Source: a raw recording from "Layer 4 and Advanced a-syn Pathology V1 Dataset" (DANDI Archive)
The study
The authors injected alpha-synuclein preformed fibrils, which seed Lewy-like aggregates, into mouse primary visual cortex (V1) and imaged neuronal calcium there in vivo, in layer 4 at 3-6 months after injection and, in another mouse line, at a later stage.

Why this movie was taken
It is one of many recordings collected to follow V1 activity, not chosen for what it shows. It is a spontaneous activity run in live Scnn1a-Cre:GCaMP8s mouse 1155, 5 months after injection; the file does not say whether this mouse got fibrils or was a control. Two-photon imaging of GCaMP8s, a calcium indicator mainly in layer 4 excitatory neurons; it brightens when they fire and does not label aggregates. Left: fluorescence, fixed contrast. Right: same field, dF/F above each pixel's 30th percentile in this clip, 0% (black) to +108% (white); fine speckle is noise, embossed edges are tissue motion. Imaged at 10 Hz, 4 raw frames averaged per frame (0.4 s); 0 to 59.6 s, an excerpt (raw frames 1112-1711 of 3000). Rigidly aligned and smoothed; bleaching not corrected. Scale not recorded; the view may be rotated or mirrored.

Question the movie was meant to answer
Which cells change in calcium signal during spontaneous activity, when, how often, and do any change together?

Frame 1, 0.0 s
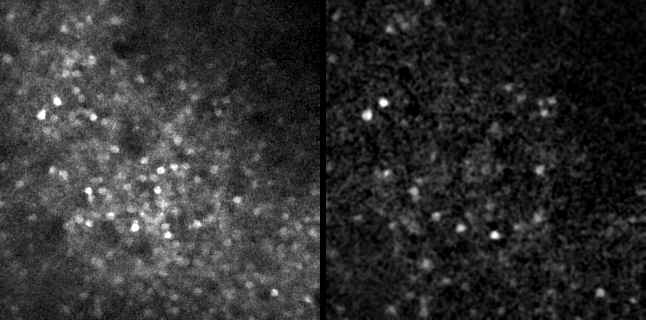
This is a patch of primary visual cortex in a living mouse, where layer 4 excitatory neurons, the main cortical target of visual thalamic input, carry GCaMP8s. When such a neuron spikes, voltage-gated channels admit calcium, the sensor binds it and brightens, and the signal falls as pumps and exchangers clear the calcium, so each flash is a slightly delayed readout of firing. Without a controlled stimulus, activity should reflect thalamic drive, recurrent excitation, local inhibition and the animal's arousal. The study asks whether seeded alpha-synuclein aggregates disturb this circuit, but aggregates are unlabelled here and this mouse's treatment is unknown, so only activity can be read.

At this moment the population is sparsely active. Many somata are visible over a haze of out-of-focus cells and neuropil, yet only a dozen or so stand clearly above their own baseline, most strongly a neighbouring pair and one cell in the denser central cluster. Several equally bright somata in that cluster show little dF/F, so their brightness probably reflects high expression or steadily raised calcium rather than a fresh burst. The unlabelled gaps are probably vessels. Whether the co-active cells share input or merely overlap by chance needs later frames.

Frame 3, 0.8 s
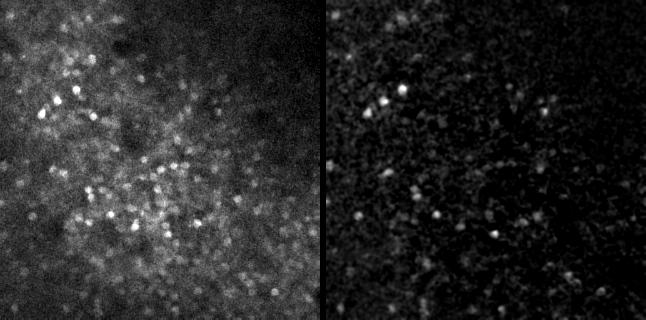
One more layer 4 neuron begins a strong calcium transient beside the already active pair: only faintly raised at 0.4 s, its soma is among the brightest by 0.8 s. That rise within one averaged frame fits a burst of spikes opening calcium channels. The pair is still elevated but softening slightly, so the newcomer joins late rather than firing in step. Shared input or local recurrent excitation could link them, but one sequence cannot separate that from chance.

Elsewhere, two touching somata swap prominence, the upper fading as the lower rises, so neighbours are not locked together. A cell in the central cluster dims gradually, consistent with calcium clearance outlasting its spikes.

The diffuse signal between somata also falls, probably as activity in surrounding axons and dendrites subsides, though a small focus shift could contribute. Some bright cluster somata dim too, so the earlier suggestion of steady brightness does not hold for all of them.

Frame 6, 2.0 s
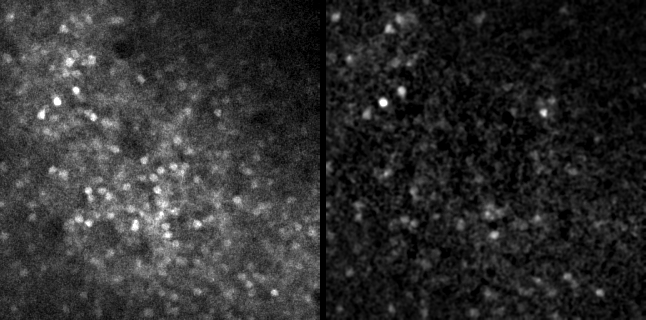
The group of three neighbouring neurons now splits into separate time courses, which argues against one shared burst. The middle cell, softening at 0.8 s, brightens again by 1.2 s and stays high to 2.0 s, so it has probably fired further spikes that outpace calcium clearance. Its original partner keeps fading, and the late-joining cell falls from its peak over about a second, as expected once spiking slows. They may share some input, but each seems to fire on its own schedule.

Elsewhere activity passes between cells: a soma left of the central cluster loses its signal by 1.6 s, the cluster's brightest cell declines slowly, and dimmer somata just above it rise at 1.6 to 2.0 s. One cell near the top also becomes active at 2.0 s.

The diffuse signal rises again from 1.6 s, reversing the earlier fall. Renewed firing in local and incoming axons could cause this, though a small focus shift remains possible.

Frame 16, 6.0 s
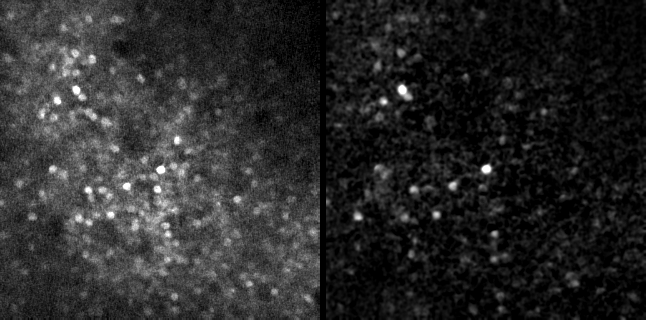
A new set of layer 4 neurons takes over as the earlier one quiets. Between 2.4 and 3.2 s several separated cells rise, including two below the central cluster, one on its left and two in the upper group, which hints at partly shared drive. A soma at the cluster's upper edge, barely raised at 3.2 s, climbs at 4.0 s, is near the top of the dF/F range by 4.4 to 4.8 s and is there again at 6.0 s. Such a multi-second plateau suggests sustained spiking rather than a single burst. A cell below and left of it strengthens over the same 4.0 to 4.8 s, so these two overlap in onset, though one episode cannot show coupling.

In the upper trio, the middle cell holds until about 5.2 s and then dims. The touching neighbour of the upper cell starts first, at 2.8 s, and peaks from 4.0 to 4.8 s; the upper cell re-intensifies only at 4.8 s, then stays bright as that neighbour weakens. This is a handover between adjacent cells rather than a shared rise, so closeness alone does not synchronise them.

Diffuse signal stays raised from 2.8 to 5.2 s, then drops by 6.0 s while several somata remain bright, probably as background input subsides around a few still-firing cells.

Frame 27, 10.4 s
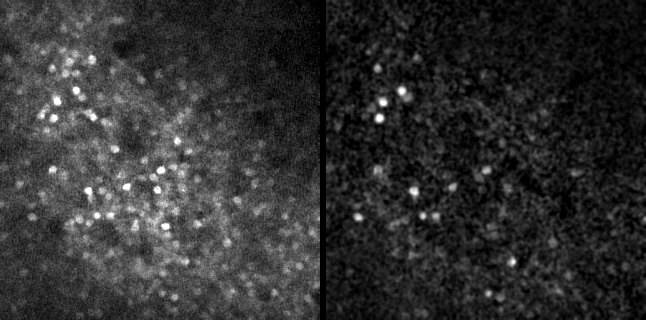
Firing in the central cluster shifts from cell to cell, so its two strongest neurons overlap without staying locked. The upper-edge soma holds its peak through 6.8 s, then fades stepwise to 10.4 s. GCaMP8s signals usually fall much faster after a brief burst, so this cell is probably slowing its firing rather than just clearing calcium. The neuron below and left of it, already active, strengthens again from 6.4 s, peaks at 7.2 s, stays high to 9.6 s and drops by 10.4 s. A lower-left cluster soma switches on at 6.8 to 7.2 s, and another soma to the left strengthens at 9.6 to 10.4 s.

In the upper group, the long-active middle cell only dips at 6.0 s and is strong again by 6.4 to 7.2 s, while the cell above it stays bright. A third soma below climbs from 8.0 s to a plateau at 9.6 to 10.4 s. Two cells that were already firing and one late recruit suggest partly shared drive, perhaps through recurrent excitation, with each cell responding on its own schedule.

An isolated neuron below the cluster switches on at 10.4 s. Diffuse signal, low at 8.8 to 9.6 s, rises at the same time, probably from renewed axonal and dendritic activity, though focus could contribute.

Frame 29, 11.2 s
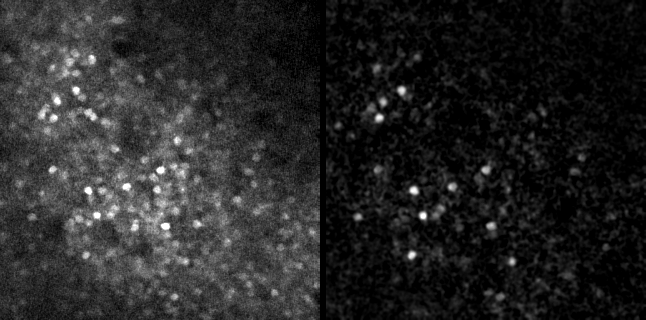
Layer 4 activity keeps changing hands, with adjacent neurons moving in opposite directions. Of two neighbouring somata at the lower left of the central cluster, similarly active at 10.4 s, one strengthens through 11.2 s while the other fades, so they are probably receiving different net excitation. A neuron below them, moderately active around 7.6 to 8.0 s and low by 10.4 s, fires again at 10.8 s and is strong by 11.2 s, a stepwise rise that suggests spiking continued beyond one brief burst. One of the brightest cluster somata also gains signal at 10.8 s and holds it at about half its dF/F range; its resting brightness does not by itself explain so modest a rise, so it is probably firing less than its strongest neighbours.

The isolated neuron that switched on at 10.4 s stays high at 10.8 s and is dimmer by 11.2 s, a short transient unlike the cluster's sustained ones. In the upper group, the middle soma declines while those above and below remain active.

Diffuse signal falls again as these cells brighten, so their rises are not simply field-wide background or focus changes.

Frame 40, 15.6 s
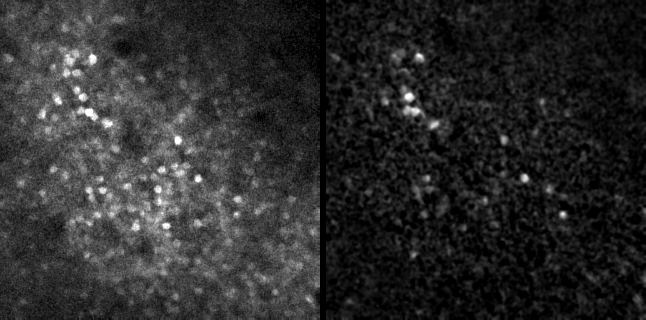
Activity moves from the central cluster to a different subset of upper-group neurons, which begin almost together but build at different rates. The three upper somata active at 11.2 s fade by 12.8 s. At 13.6 to 14.0 s a soma touching the uppermost, a touching pair just below it and another upper neuron all start within about one frame of each other; a further neighbour starts weakly then too but is strong only at 15.2 to 15.6 s. Near-common starts with unequal climbs suggest shared input reaching cells with different spike rates, perhaps amplified by recurrent excitation, though chance is not excluded.

The central cluster weakens over several seconds; its lowest active neuron holds until 13.6 s before fading. Two neurons to its right start separately, near 12.0 and 12.8 s, but both dip at 14.0 s and recover by 14.8 s, and a soma on the cluster's left dips with them at 14.0 s, a hint of common input.

Diffuse signal is higher at 15.6 s. Small motion or focus change may contribute, but the upper rises began while it was low.

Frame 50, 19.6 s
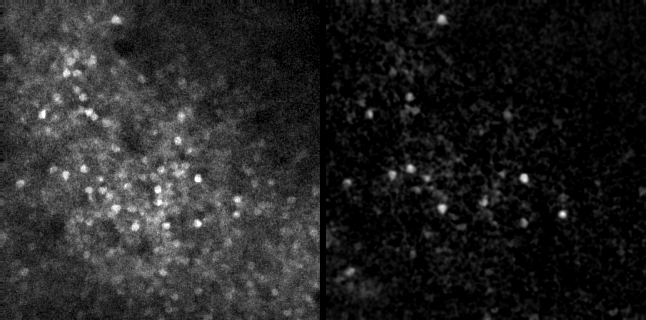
Activity leaves the upper group over about four seconds, but its layer 4 neurons drop out one by one, so no shared off-switch is evident. The uppermost soma fades by 16.4 s, the touching pair weakens by 16.8 s, and their lower neighbour is nearly gone by 18.4 s. The soma just above the pair instead strengthens again to a peak at 17.2 to 17.6 s and declines from 18.0 s, so it was probably still spiking after its neighbours slowed.

New cells start around the central cluster: one on its left at 18.0 s, one toward its lower right at 18.4 s, another below the first at 18.8 s, and a weaker neighbour by 19.6 s. An isolated neuron near the top is active from 17.6 s and stays so, showing that sustained firing does not need active neighbours in view.

Right of the cluster, the two neurons with possible common input part ways: the lower one fades by 16.8 s while the upper stays bright. Both are strong again at 19.6 s, so any shared drive is only partial. Diffuse signal is low at 19.6 s, so these somatic signals are not a field-wide rise.

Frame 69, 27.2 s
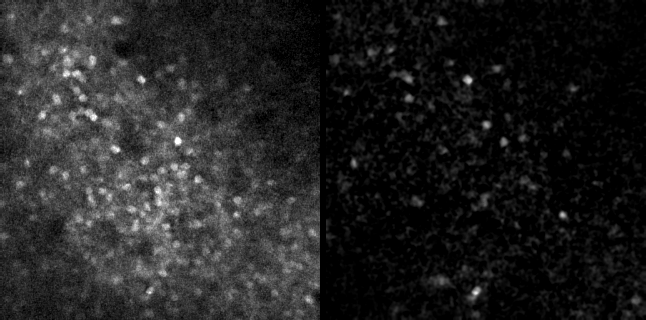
Layer 4 firing leaves the central cluster and reappears in a scattered group above it, again by staggered starts rather than a common switch. One cluster soma holds a plateau from 20.0 to 21.2 s as its left neighbour fades; by 23.2 s most of the cluster is near baseline. A soma above it is strong at 23.2 s, two nearby cells join by 24.8 s, and by 26.0 s the upper-left one is strongest while the first weakens. Another neuron farther up, weakly active from 24.4 s, climbs steadily from 26.0 s and is strong at 27.2 s. Partly shared input with different firing times could explain this, but a chance sequence cannot be excluded.

The isolated top neuron peaks at 20.0 to 21.2 s and then declines slowly, probably firing less. A neuron near the lower edge, active from 22.0 s, dims by 26.0 s and strengthens again, which suggests renewed spiking.

Right of the cluster, the upper neuron is near silent from 23.2 s while the lower stays moderately active, dips by 26.0 s and recovers by 26.8 to 27.2 s. Common input to this pair is therefore intermittent at most.

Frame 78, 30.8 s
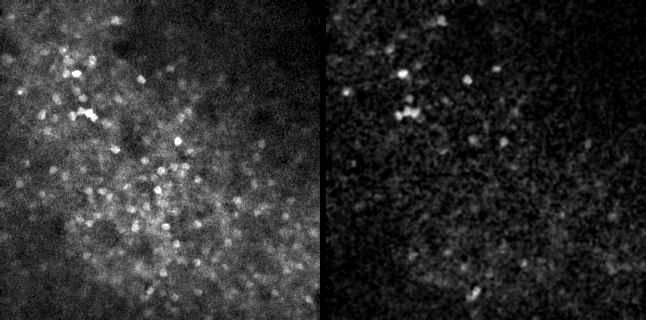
Layer 4 neurons in the upper group now fire in the closest thing to a joint event so far. One soma there, a row of touching somata just below it and a separate neuron near the field's edge are faint at 27.2 s. The edge neuron leads at 27.6 s as the upper soma begins to rise; the upper soma and most of the row climb steeply at 28.0 to 28.4 s, and the row's outer cell fills in by 28.8 to 29.2 s. The isolated neuron already strong at 27.2 s rises further over the same second. Near-simultaneous onset across separated cells favours shared input more than earlier sequences did, with local recurrent excitation perhaps adding the later cells, though 0.4 s averaging hides finer order. Most stay bright to 30.8 s, so spiking probably continues. The edge neuron dims somewhat from its 28.4 to 28.8 s peak, so the duration is not fully shared.

The central cluster stays mostly near baseline, so this is local recruitment. The lower neuron to its right fades after 28.8 s. Diffuse signal rises toward the lower field by 30.8 s, after the upper onsets, so it cannot explain them.

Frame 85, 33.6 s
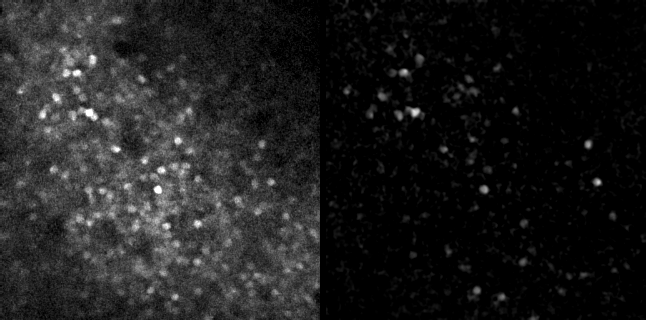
The near-joint event in the upper layer 4 group breaks up cell by cell, so whatever recruited these neurons together did not also end their firing together. The edge neuron fades by 31.6 s and the upper soma weakens from 32.0 s. In the touching row, the left part dims while one soma stays strong to 33.2 s and is still raised at 33.6 s, probably because it keeps spiking. A neighbour to the row's upper left joins at 32.8 s.

Activity also restarts in and beyond the central cluster. One of its brightest somata rises around 31.6 to 32.0 s and holds to 33.6 s. Well to its right, one neuron is strong by 32.0 s and another below it by 32.8 s. A cell below the cluster brightens at 32.8 s but is nearly gone by 33.6 s, the briefest of these responses. The overlap is compatible with partly shared drive, but it could be chance.

Diffuse signal drops sharply at 33.6 s, perhaps as neuropil activity subsides or focus shifts, while these somata remain active.

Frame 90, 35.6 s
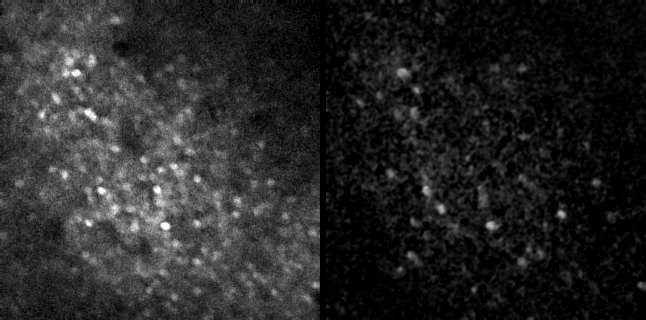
Layer 4 activity leaves the upper group and builds again around the lower and left side of the central cluster, by staggered recruitment. A neuron well to the cluster's right restarts at 34.0 s and is strong from 34.8 s. A left-side soma starts over 34.0 to 34.4 s and stays active to 35.6 s, and the upper of the two neurons right of the cluster rises more weakly over the same second. These are the three cells that dipped together at 14.0 s, so their new overlap favours a recurring shared input over a single coincidence, though it does not identify its source. A soma at the cluster's lower edge climbs at 35.2 s and is strong by 35.6 s, when the left cell's upper-left neighbour also brightens.

The last strong soma of the upper row fades gradually after 34.0 s, probably as its firing slows, while a soma above it strengthens again at 35.6 s. The two far-right neurons separate: the upper is nearly gone by 35.6 s, the lower only dimmed.

Diffuse signal rises from 34.8 s, after the first new somatic onsets. Neuropil activity or slight motion could explain it, so the faintest late rises are uncertain.

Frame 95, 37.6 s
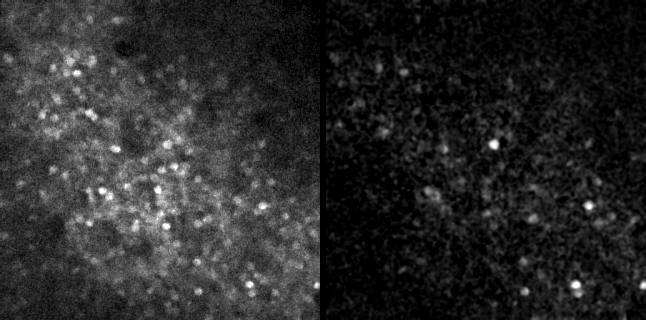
Layer 4 firing passes through a brief lull and restarts in a different set of cells, mostly toward the lower right of the field. The soma at the central cluster's lower edge, strong at 35.6 s, fades by 36.4 s, a much shorter response than the cluster's earlier plateaus. The remaining far-right neuron is nearly gone by 36.8 s. On the cluster's left, the upper neighbour outlasts its partner to 36.8 s before weakening.

At 37.2 s two touching somata near the lower edge and a third to their left appear together. At 37.6 s a soma just above the cluster and another far to its right jump near the top of the dF/F range. Such steep rises fit bursts of spikes, and the near-coincidence across distant cells suggests a shared input or arousal change, though chance remains possible. A neuron at the right edge was already active by 36.0 s, so it started independently.

Diffuse signal rises from 37.2 s with these onsets, consistent with renewed neuropil activity, but focus could contribute.

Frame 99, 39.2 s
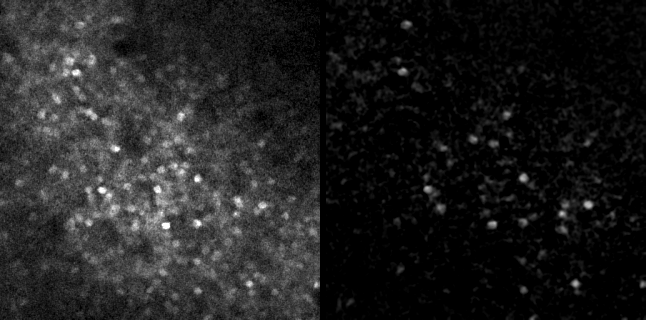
Layer 4 firing spreads from the 37.6 s set to new neurons, while the earlier cells wind down at different rates. The soma above the central cluster stays high at 38.0 s and fades from 38.4 s, just as its left neighbour rises. The dark spot beside it is another soma that keeps its place but falls below its usual level, so the bright cell's burst is a real, separate transient. The far-right neuron stays strong to 38.8 s, and the upper cell of the lower-edge pair fades more gradually, probably as its spiking slows.

Two separated neurons, one on the cluster's upper right and one beside the far-right cell, climb at 38.0 s, jump at 38.4 s and remain active. They are the same two that dipped together at 14.0 s and restarted together around 34.0 s, so this third match favours a recurring shared input, though their separate firing at other times shows it is only partial. A soma at the cluster's lower edge builds through 39.2 s.

Diffuse signal collapses by 39.2 s while these somata stay active. Reduced neuropil activity or a focus shift could explain that, so two upper-field cells that stand out then are uncertain onsets.

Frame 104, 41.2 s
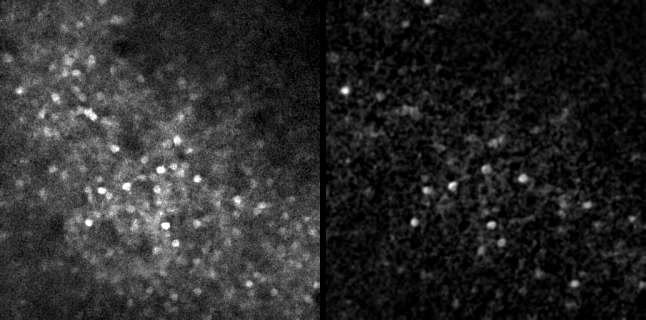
Layer 4 firing builds again around the central cluster by staggered recruitment, while a separate neuron at the upper-left edge fires strongly on its own schedule. A soma at the cluster's lower left is faint at 39.6 s, strong by 40.0 s and still high at 41.2 s, so it probably keeps spiking. The edge neuron starts at 40.4 s and nears the top of the dF/F range by 40.8 s, a steep rise that fits a burst. Within the cluster, one soma begins around 40.4 to 40.8 s and, at 41.2 s, becomes strong just as a neighbour above it and another below the cluster stand out. The cluster's upper-right neuron, which had dimmed, re-intensifies in that same frame. This near-coincidence fits partly shared excitation, but chance remains possible.

The two upper-field cells called uncertain at 39.2 s stay raised to 40.4 s and then fade, which makes real transients likelier. Diffuse signal recovers from 40.0 s, probably through neuropil activity or focus, but it cannot explain such cell-specific rises.

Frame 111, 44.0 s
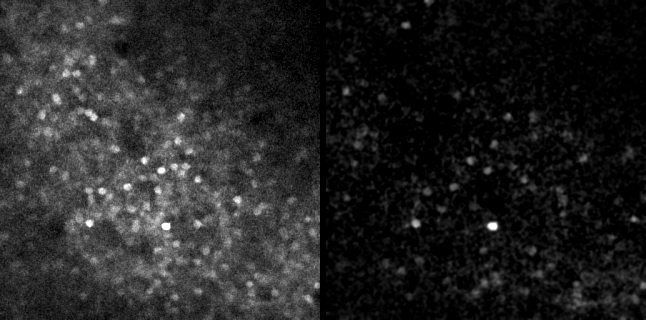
Strong firing passes between two separated neurons of the central cluster while most of the 41.2 s group winds down. A soma in the upper cluster, already moderately raised, climbs to the top of the dF/F range by 42.0 s, starts fading after 42.8 s and is weak by 44.0 s. A brighter soma below it stays moderate until 42.4 s, then is at the display ceiling by 43.2 s and remains there, so it has probably moved from slow to sustained rapid spiking, though the ceiling hides finer changes. Their offset peaks argue against one shared burst, but do not show that one drives the other.

The upper soma's upper-left neighbour peaks later, near 43.2 s. The cluster's right-hand cell fades by 42.4 s but jumps back at 42.8 s in the same frame as its far-right partner, a soma on the cluster's left and a right-edge neuron, another brief match among cells that have risen together before. The two somata below the cluster weaken by 43.2 s, and a lower-left neuron dims, then strengthens again by 44.0 s, suggesting renewed spiking. Diffuse signal falls across much of the field by 43.6 s while the ceiling cell stays bright, so neuropil or focus cannot explain its plateau.

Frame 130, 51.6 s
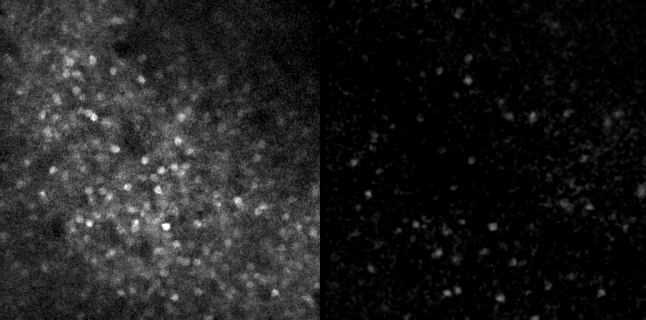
Strong layer 4 firing passes to two other separated neurons and then thins into scattered weak activity. The central cluster's ceiling cell weakens by 45.2 s and is only modestly raised from 46.4 s, as expected once rapid spiking slows and calcium clears. Meanwhile the lower-left neuron, already re-strengthening at 44.0 s, reaches the ceiling by 44.4 to 44.8 s, so it overlaps the cluster cell's plateau for about a second. A soma beside the central vessel-like gap starts from baseline at 44.4 s and peaks at 45.2 s. That soma is down to about a quarter of its peak by 48.0 s and only partly recovers by 48.8 and 50.4 s. The lower-left cell dips at 48.0 s but stays active to 50.4 s, probably through repeated spiking, so any shared drive does not set their durations. A third cluster soma peaks separately near 48.0 s.

By 51.6 s these cells are weak, and modest signals lie mainly along the lower field and right edge. Diffuse signal rises at 48.0 and 50.4 s and falls between; neuropil activity or slight focus shifts could explain this, making faint somatic rises then uncertain.

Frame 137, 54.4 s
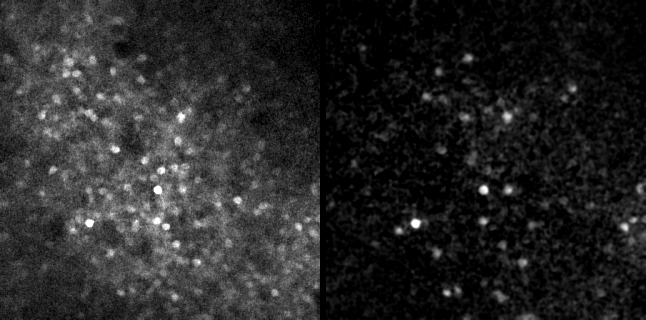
Layer 4 firing rebuilds from the weak, scattered state in steps, ending with strong activity in separated neurons. Two neighbouring somata above the central cluster rise together over 52.0 to 52.8 s, but the right one fades by 54.4 s while the left stays active, so any common input does not fix their durations. A lower-left neuron starts by 52.4 s and climbs to the dF/F ceiling by 54.4 s, probably through accumulating spikes. Its immediate neighbour starts with it, sinks by 53.6 s and returns at 54.4 s, which fits partly shared drive.

A central-cluster soma is faint at 53.6 s, strong at 54.0 s and at the ceiling by 54.4 s, a steep rise that fits a burst; the cell to its right follows at 54.4 s. A right-edge neuron had already switched on by 53.6 s.

Diffuse signal rises from 53.6 s, after the first onsets. Renewed neuropil activity or a focus shift could cause it, leaving the faintest late upper-field rises uncertain.

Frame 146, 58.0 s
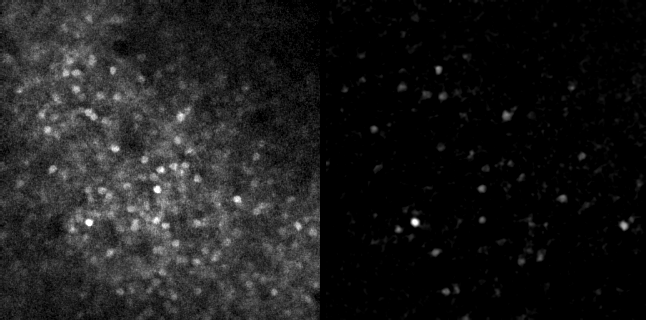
Layer 4 firing narrows again after the rebuild, leaving one lower-left neuron as the only cell still near the dF/F ceiling. It sits at the ceiling from 54.4 to about 56.4 s and slips only slightly by 58.0 s, so it has probably kept spiking fast enough to offset most calcium clearance, though the ceiling hides finer changes. Its immediate neighbour is strongest near 56.0 s and then weakens, so their shared start did not become a shared duration. The central-cluster soma that had burst at 54.4 s loses about a third of its signal by 56.0 s and is modest by 57.2 s, while the cell to its right drops out sooner.

New recruits start separately: a left-edge neuron is strong at 55.2 s, peaks around 56.0 to 56.4 s and is nearly gone by 58.0 s, an upper-group soma becomes strong only at 56.8 s, and a neuron right of and below the cluster jumps briefly at 56.0 s. Such offset episodes fit partly independent firing better than one common event.

Diffuse signal falls from 57.2 to 58.0 s with signs of tissue motion at 57.6 s, so the simultaneous dimming of many fainter somata may not be real silencing.

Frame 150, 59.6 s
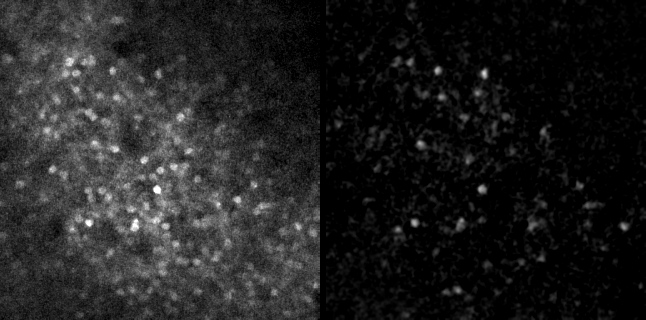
The last strong layer 4 response winds down as firing restarts elsewhere. The lower-left neuron is already slipping from the dF/F ceiling at 58.4 s and fades steadily to about half its peak by 59.6 s. This is far slower than GCaMP8s decay after a brief burst, so its spiking is probably slowing rather than stopping at once. Its immediate neighbour instead strengthens at 58.8 to 59.2 s before dimming, so the two still keep separate time courses.

A neuron to the right of the upper group, at baseline through 58.8 s, is strong at 59.2 s and remains so, and an upper-group soma re-strengthens with it. A soma above and left of the central cluster stands out at 59.6 s, when one of the cluster's brightest somata also re-strengthens.

Diffuse signal jumps at 59.2 s after slight tissue displacement at 58.8 s, so renewed neuropil activity and focus are hard to separate and the fainter rises are uncertain. The new strong neuron rises far above its surroundings, so its onset is not a background change.

